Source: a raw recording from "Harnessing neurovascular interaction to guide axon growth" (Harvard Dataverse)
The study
The authors grow microvessels from human brain endothelial cells (hCMEC/D3, unlabelled) and GFP-labelled human brain vascular pericytes in collagen/hyaluronan hydrogels inside microfluidic devices, for use in spinal cord repair. No neurons or axons are described in this assay.

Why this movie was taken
It is one of several stage positions recorded in the barrier assay, in which 4-kDa FITC-dextran is perfused through the gel, outside the vessels, with or without thrombin. Here the file name indicates a high-hyaluronan gel, static culture (read as grown without flow) and no thrombin. Culture day 5 is taken from the paper; cells and dye are also inferred from it. Grey is 488 nm fluorescence, so GFP (bright cells) and dextran (diffuse) share one channel; dye-excluding cells or lumens look dark. Single confocal plane, 39 frames, 92.6 s apart, 0 to 58.7 min, 0.82 µm/pixel. Perfusion onset and pump rate are unrecorded. The movie is smoothed and shrunk, with one fixed contrast (gamma 0.7), and not registered, so gel or focus drift can shift cells or take them out of the plane. Abrupt view changes and horizontal seams are artefacts. Fields from one device may overlap, and a field need not contain a lumen.

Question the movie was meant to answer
How does dextran fluorescence inside any microvessel lumen compare over time with that in the surrounding gel?

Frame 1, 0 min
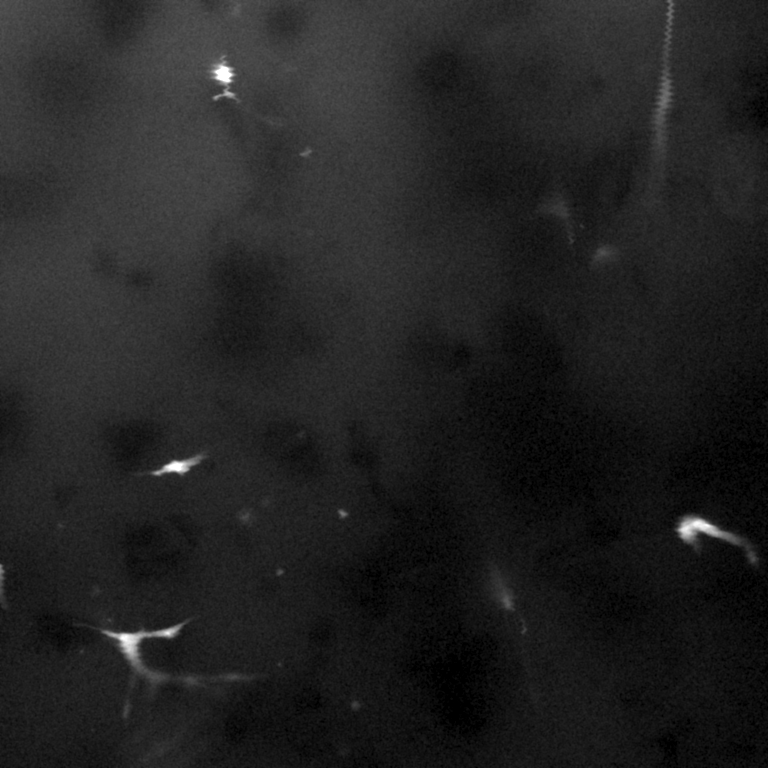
This gel is a simplified brain microvessel bed. Unlabelled hCMEC/D3 endothelial cells can assemble into tubes in the collagen/hyaluronan matrix, and GFP-expressing pericytes extend processes through the matrix or along vessels. In brain capillaries, endothelial tight and adherens junctions restrict passage between cells, and pericyte contact and signalling help maintain them. Here 4-kDa dextran is supplied from the gel side, so an intact wall should keep a lumen darker than its surroundings, while a leaky one would let it fill. Such a small tracer tests the barrier stringently. Without thrombin, which opens junctions through PAR1 and Rho-driven contraction, this field should report baseline tightness, in vessels probably lacking the conditioning that flow gives.

At the start, the pericytes are sparse and mostly separate: one is branched with long processes, another is a short spindle, and one is compact and rounded, perhaps stressed or seen end-on. Diffuse signal is low and uneven, higher toward the upper left than the lower right, which fits dextran beginning to arrive from that side, though uneven illumination or background could look the same. Soft-edged dark patches probably mark dye-excluding endothelial cells or lumens, but none shows a continuous wall, so no lumen can be identified yet.

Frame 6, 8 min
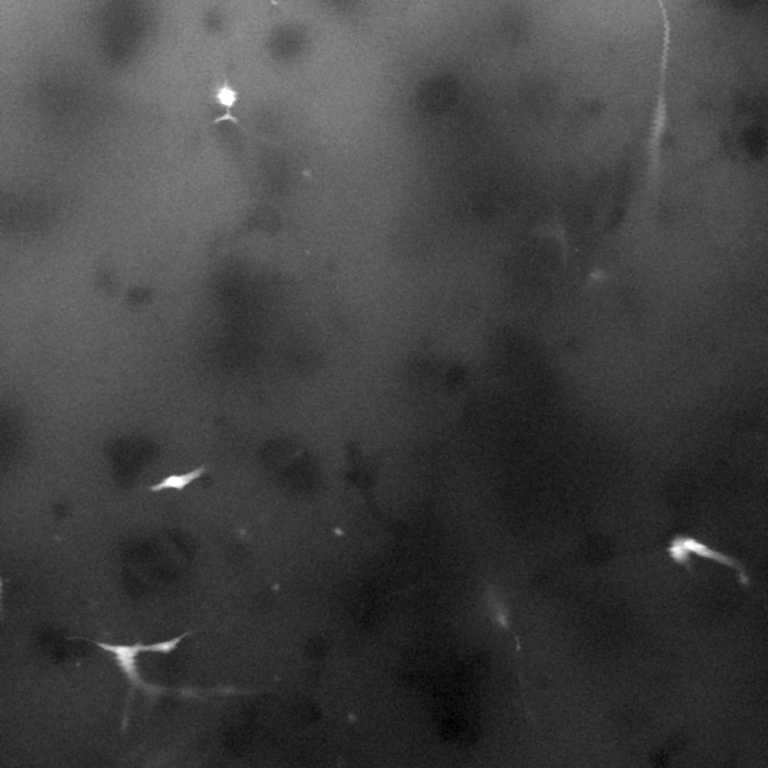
The gel is filling with 4-kDa dextran. Extracellular signal already rises by the second frame (1.5 min), roughly doubles by 6 min, and climbs most strongly in the upper part of the field; by 8 min the lower right has also risen about threefold. This settles the earlier doubt: uneven illumination may contribute to the gradient, but cannot explain the progressive rise. The pace fits a small tracer moving through hydrated matrix. Dextran of this size diffuses at about 135 µm²/s in solution and only slightly slower in plain collagen gel (PMC3842966), so crossing this field of about 630 µm by diffusion alone should take some 25 min or more; hyaluronan could slow it, and perfusion-driven flow could help.

Rounded, dye-excluding bodies now stand out against the filling gel, probably unlabelled endothelial cells or clusters. Their interiors brighten too, but stay at about two-thirds of the nearby gel, which tracer above and below the plane could produce, so this is not evidence of leakage. No walled lumen is apparent, so barrier function cannot be judged.

The pericytes keep their shapes. They shift together with the dark bodies, by about 18 µm in the upper field but only 11 µm at lower left. Such uneven but shared movement means that the gel is stretching as well as drifting, and it is not migration.

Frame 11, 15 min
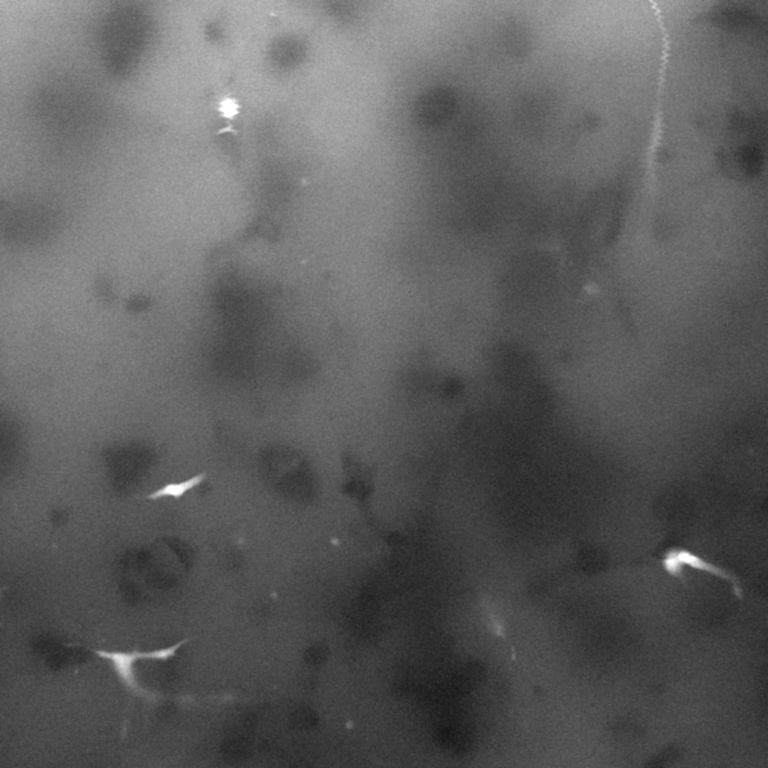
Dextran is still loading the matrix, and nothing suggests equilibrium yet: extracellular signal climbs in every frame, and the upper gel stays well ahead of the lower right. Continued supply from that side, probably by diffusion plus some flow, would sustain this gradient.

As the gel brightens, the unlabelled cells emerge in negative. Angular bodies in the lower half sharpen, and a thin dark strand now links one of them toward the right-hand pericyte. These are probably endothelial cells with slender processes, revealed by the tracer rather than newly grown. Brighter seams divide two of the clusters, perhaps dextran in clefts between cells, though a GFP process could look similar. No body shows a walled lumen, so permeability remains untestable.

The pericytes keep their main shapes and again shift with nearby dark bodies, least at lower left, so the gel is still moving. Their faintest processes fade, probably through focus drift and rising background rather than retraction; serration of the long upper process is an imaging artefact, not beading.

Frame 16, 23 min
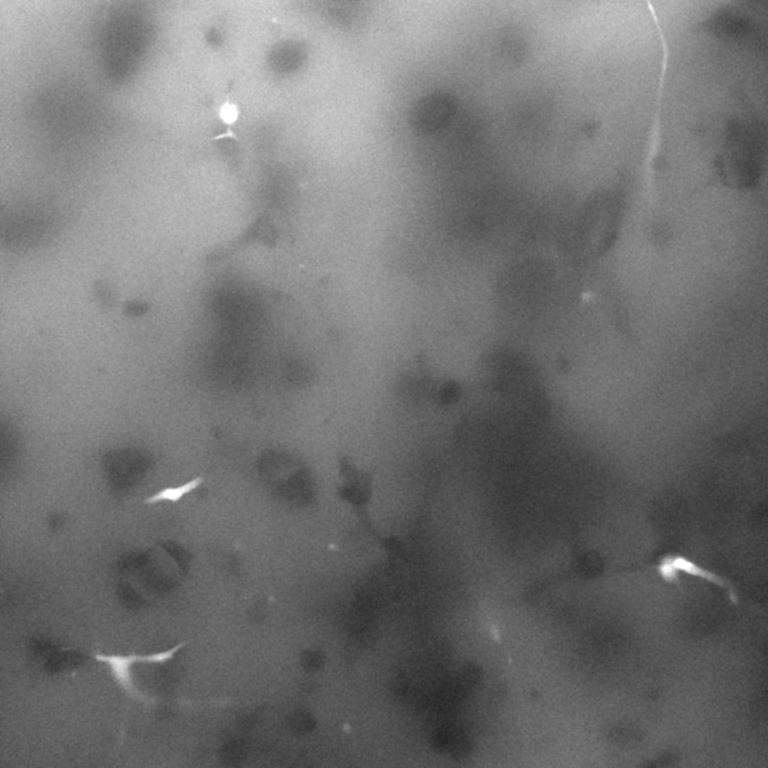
Dextran is still accumulating throughout the matrix, and the slow-filling lower field now gains proportionally more (about 45%) than the upper gel (about 25%). The upper gel stays well ahead, so supply from that side probably continues, but the relative gradient is flattening, as expected when a small tracer spreads over tens of minutes.

The rising tracer shows more of the unlabelled cells' architecture. A cell in the lower middle has a slender dark process running to a small neighbouring body, and the strand toward the right-hand pericyte stays visible. These cells are probably endothelial and contacting neighbours, but the strands are too thin to show lumens. In the lower-left cluster, the seam between dark bodies keeps close to gel level, rising in step with the gel as it has since 8 min. A GFP-positive process would add a fixed signal rather than one that grows with the tracer, so this favours dextran in an intercellular cleft open to the gel.

Beside the lower end of the long upper GFP process, unlabelled cells partly outline an oval with a paler slit about 15 µm wide. It could be a small lumen or a gap between cells, but the far side has no distinct wall, so barrier tightness remains untested.

The pericytes show no clear remodelling. They and neighbouring dark bodies still shift together, more slowly than before, and faint GFP-positive processes fade along an unchanged course, which fits focus drift and rising background better than retraction.

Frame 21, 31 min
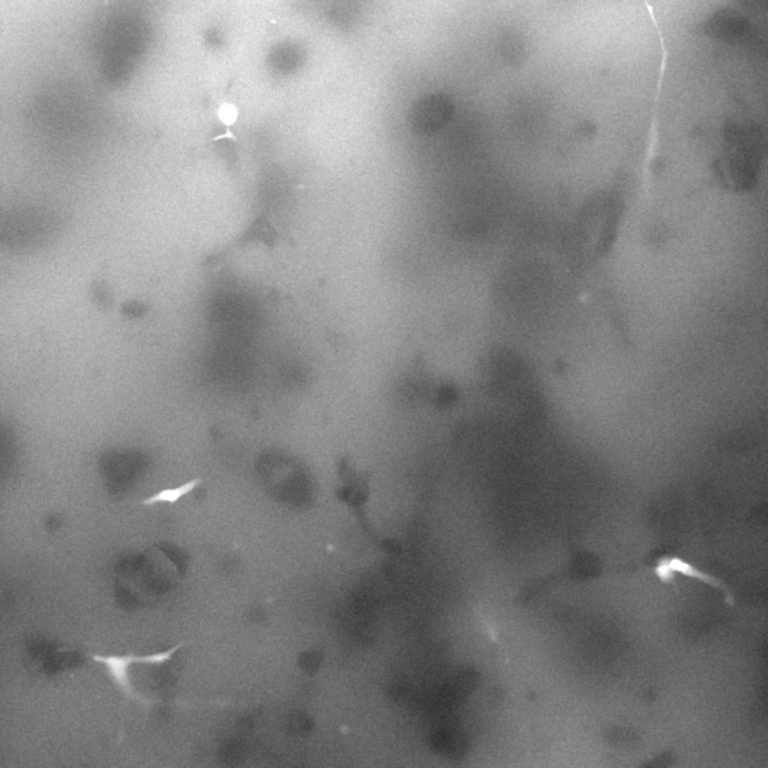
The matrix is still taking up 4-kDa dextran: extracellular signal rises gradually across the field, including the slow lower right, while the upper gel stays ahead. Supply from that side probably continues, and the gel has not equilibrated.

Near the right-hand pericyte, the stronger negative contrast shows that the unlabelled cell has processes on two sides, a thin one toward the pericyte and a broader one pointing away. This elongated form suggests an endothelial cell spanning the matrix, though contact with the pericyte is unproven and no lumen is visible. The oval body left of the lower-middle cell is crossed by a pale band, one of the seams noted at 15 min. The band stays just below gel level, much as the seam in the lower-left cluster does. A cleft between two adjoining cells fits best, although a narrow lumen or tracer above and below the plane is possible, so it is not evidence of leakage.

The pericytes keep their shapes. They and neighbouring dark bodies shift together by only 1–3 µm, least at upper left and upper centre, so the earlier gel movement has nearly stopped.

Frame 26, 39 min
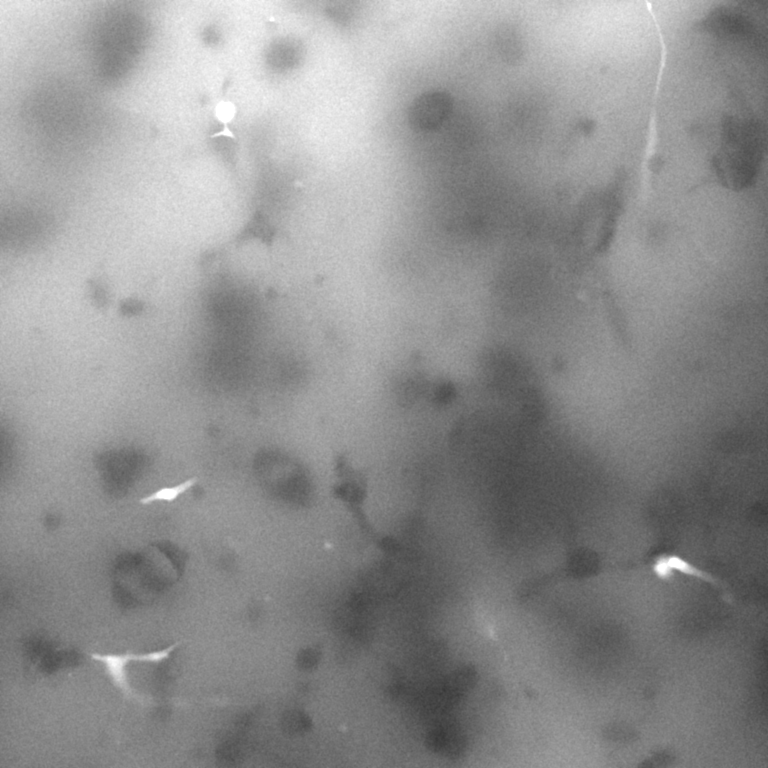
Dextran is still loading the matrix, more slowly: the gel brightens by 10–20%, with the largest proportional gain in the lower field, while the upper gel keeps its lead. The broad shadow right of centre lightens in proportion to the gel around it and stays darker. That fits an out-of-plane, dye-excluding cell mass shading the view better than gel that fills slowly; without a sharp wall, it cannot be read as a protected lumen.

The oval body left of the lower-middle cell keeps its pale band between two dark parts, at a steady fraction of gel brightness, which continues to favour a cleft between adjoining cells over a small lumen. Near the right-hand pericyte, the unlabelled cell's thin process now seems to run toward a small dark body beside the pericyte, so its partner may be another unlabelled cell.

The whole field now begins to move back the way it came, pericytes and dark bodies together, by only 1–2 µm. A gel that deformed and is relaxing would do this; a link to perfusion pressure is a guess. The pericyte's far tip fades while the rounded pericyte's short processes sharpen, fitting a shift of focal plane rather than remodelling. Barrier tightness remains untested.

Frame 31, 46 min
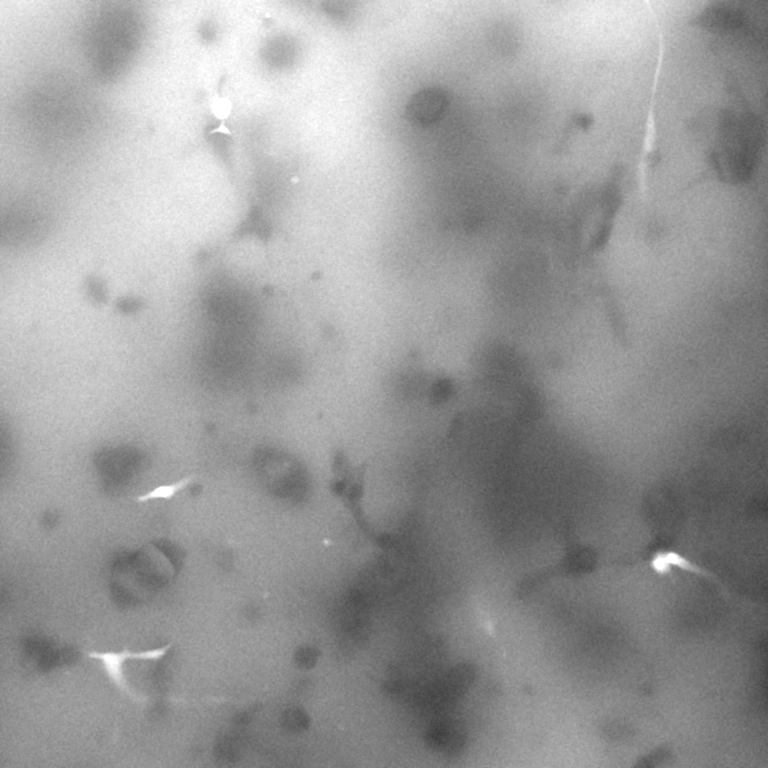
The matrix is still taking up 4-kDa dextran. Extracellular signal rises by a similar amount across most of the field, so the proportional gain is largest in the lower gel (about 12–15%) and smallest in the upper gel (about 7–9%). The central shadow lightens at the same relative pace as the gel beside it. The upper gel still leads, but its lead has stopped widening, so spread is beginning to catch up with supply.

Below the rounded pericyte, a smooth, convex dextran-rich region meets a narrow dark band that is probably an unlabelled cell or process. This edge holds its shape, so it could be a fluid pocket or looser matrix; without a complete wall it cannot be called a vessel.

The lower-middle cell now resolves into several small lobes above its slender process, and a faint strand appears beside a small dark body at upper right. Focus drift probably reveals both, rather than growth. The oval body's pale band has not changed relative to the gel, so a cleft remains likelier than a small lumen; neither can be confirmed.

Pericytes and dark bodies continue their shared return movement, and the long upper process fades at its far end while sharpening lower down, favouring drift over retraction. Barrier function remains untested.

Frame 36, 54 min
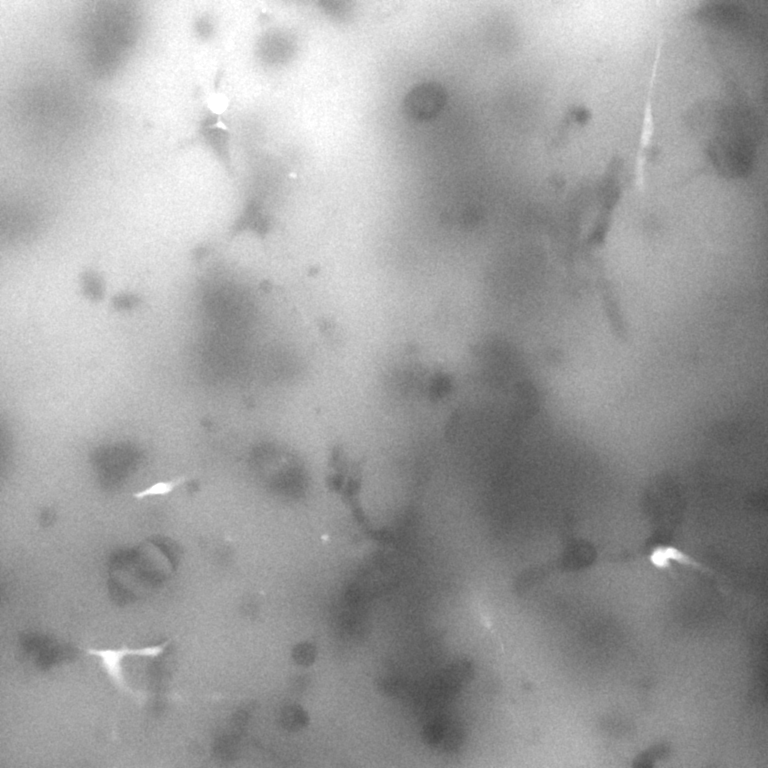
Dextran uptake has slowed sharply. The upper gel is close to a plateau, gaining only about 3–4% since 46 min, while the lower field still gains about 10%. The upper gel therefore keeps its lead, but the gap is now closing: tracer continues to spread although the best-supplied region has almost stopped filling.

The small dark body beside the right-hand pericyte now looks joined by a tapering neck to the larger dark mass above it. It is therefore probably one end of an unlabelled cell lying against the pericyte, although overlap in depth could mimic contact. A second unlabelled cell, with thin processes, now shows beside the rounded pericyte. The round body at upper centre, about 35 µm across, shows a faintly paler middle inside a dark rim. That could be a small lumen in cross-section, but the middle is only a few percent paler, and the whole body has stayed at about two-thirds of nearby gel since the start, much like solid cells elsewhere. The oval body's pale band persists unchanged.

A faint GFP-positive process in the lower field sharpens as the long upper one thins at its far end. With pericytes and dark bodies moving together by 2–4 µm, drift remains likelier than remodelling. Barrier tightness is still untested.

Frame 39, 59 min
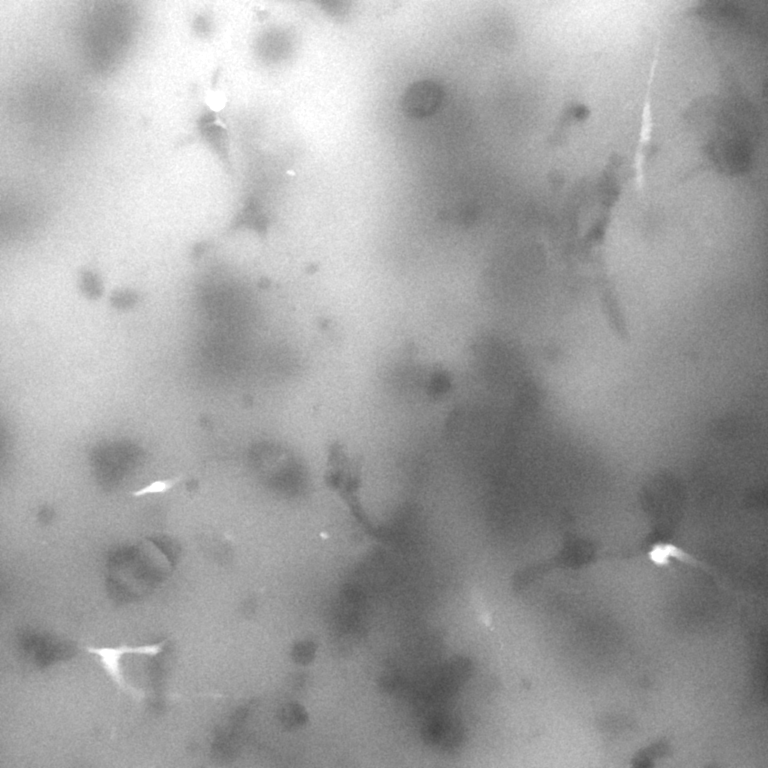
Dextran loading has almost levelled off in the upper gel, which gains no more than about 2% in the last five minutes, but the lower field still gains 3–4%. The matrix therefore ends as a slowly flattening gradient, not as a uniform equilibrium: the upper third remains about 1.6 times as bright as the lower third.

Near the right-hand pericyte, the unlabelled cell now looks angular and continuous with its broad process, supporting one elongated, probably endothelial cell. The lower-middle cell still shows two separate small lobes above its slender process, as distinct as before. They could be two small cells or two parts of one, and a single plane cannot decide. Because cells also shift together and GFP-positive processes fade or sharpen locally, drift explains these changes better than remodelling within five minutes.

The round body at upper centre keeps its dark rim, with a middle only marginally paler, and remains at about two-thirds of gel brightness. Solid-looking cells behave the same way, so a small lumen is unproven. Without a confirmed lumen, this hour shows dextran filling the gel around cells, not whether baseline vessel walls are tight or leaky.

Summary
This gel is a simplified brain microvessel bed: unlabelled endothelial cells and GFP-expressing pericytes share a collagen/hyaluronan matrix. An intact endothelial wall would slow dextran entry from the gel into a lumen. Dextran was already entering when recording began: signal rose by 1.5 min, doubled by about 6 min, climbed strongly to 15 min and then ever more slowly. By 59 min the upper gel had nearly levelled off while the lower field was still filling. The upper gel led throughout, so the tracer probably entered from that side by diffusion plus some flow. Its lead over the lower gel shrank from nearly threefold at 8 min to about 1.6-fold, leaving a flattening gradient rather than uniform filling.

As the gel brightened, dye-excluding cells appeared in negative, probably endothelial. From 15 min some showed slender processes, and by 59 min the one near the right-hand pericyte looked elongated and angular. Most were isolated cells or small clusters, with no continuous tube in this plane. The pericytes kept their main shapes. Pericytes and dark bodies moved together, 20–35 µm one way over about 30 min and then partly back. The distance differed across the field, so the gel itself deformed. In an overlapping position of the same experiment, cells near the shared edge moved similarly while those farther away hardly moved, which also argues against simple stage drift. A rise and settling of perfusion pressure could do this, but nothing here reports pressure. Local fading or sharpening of processes fits focus change better than remodelling.

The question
This movie does not answer the question, because no lumen with a continuous wall can be identified in any frame. It answers only the gel half: extracellular dextran rises fast to 15 min, then more slowly to 59 min. Dark bodies stay dimmer than nearby gel throughout. From 15 min onward their interiors hold a nearly constant 60–80% of gel brightness, so they neither catch up nor fall behind. The round upper-centre body, with a slightly paler middle at 54–59 min, stays at about two-thirds from start to end, and small, solid-looking cells do much the same. Cytoplasm would exclude dye whether or not any vessel wall was tight, and tracer above and below the plane would give this proportional brightening, so it shows neither leakage nor tightness. A second candidate, the paler slit among unlabelled cells beside the lower end of the long upper GFP process, lacks a distinct wall on one side. Baseline tightness is untested here.

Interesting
1. The lower-left cluster contains a curved seam that follows the gel at about 85–95% of its level throughout, and the oval body nearby has a similar band. A GFP-positive process would add a fixed signal, so these are probably intercellular clefts open to dextran, or early cavities. Confidence is moderate. Red dextran, z-stacks and ZO-1 or VE-cadherin staining would distinguish these.

2. An unlabelled cell appears to taper onto the right-hand pericyte, with another process approaching from its left, most clearly at 54–59 min; another unlabelled cell lies beside the rounded pericyte. This could be early endothelial–pericyte recruitment. In other 3D co-cultures, endothelial cells attract pericytes through signals including PDGF-BB (PMC9441561). Confidence is low to moderate, because overlap in depth could mimic contact. Endothelial membrane labelling, N-cadherin staining and longer three-dimensional imaging would test it.

3. The broad central shadow stays dark, yet from 15 min its relative rise nearly matches that of the surrounding gel. This favours shading by out-of-plane cells over locally dense hyaluronan slowing transport; confidence is moderate. Z-stacks, labelled hyaluronan and local photobleaching recovery of dextran would separate them.

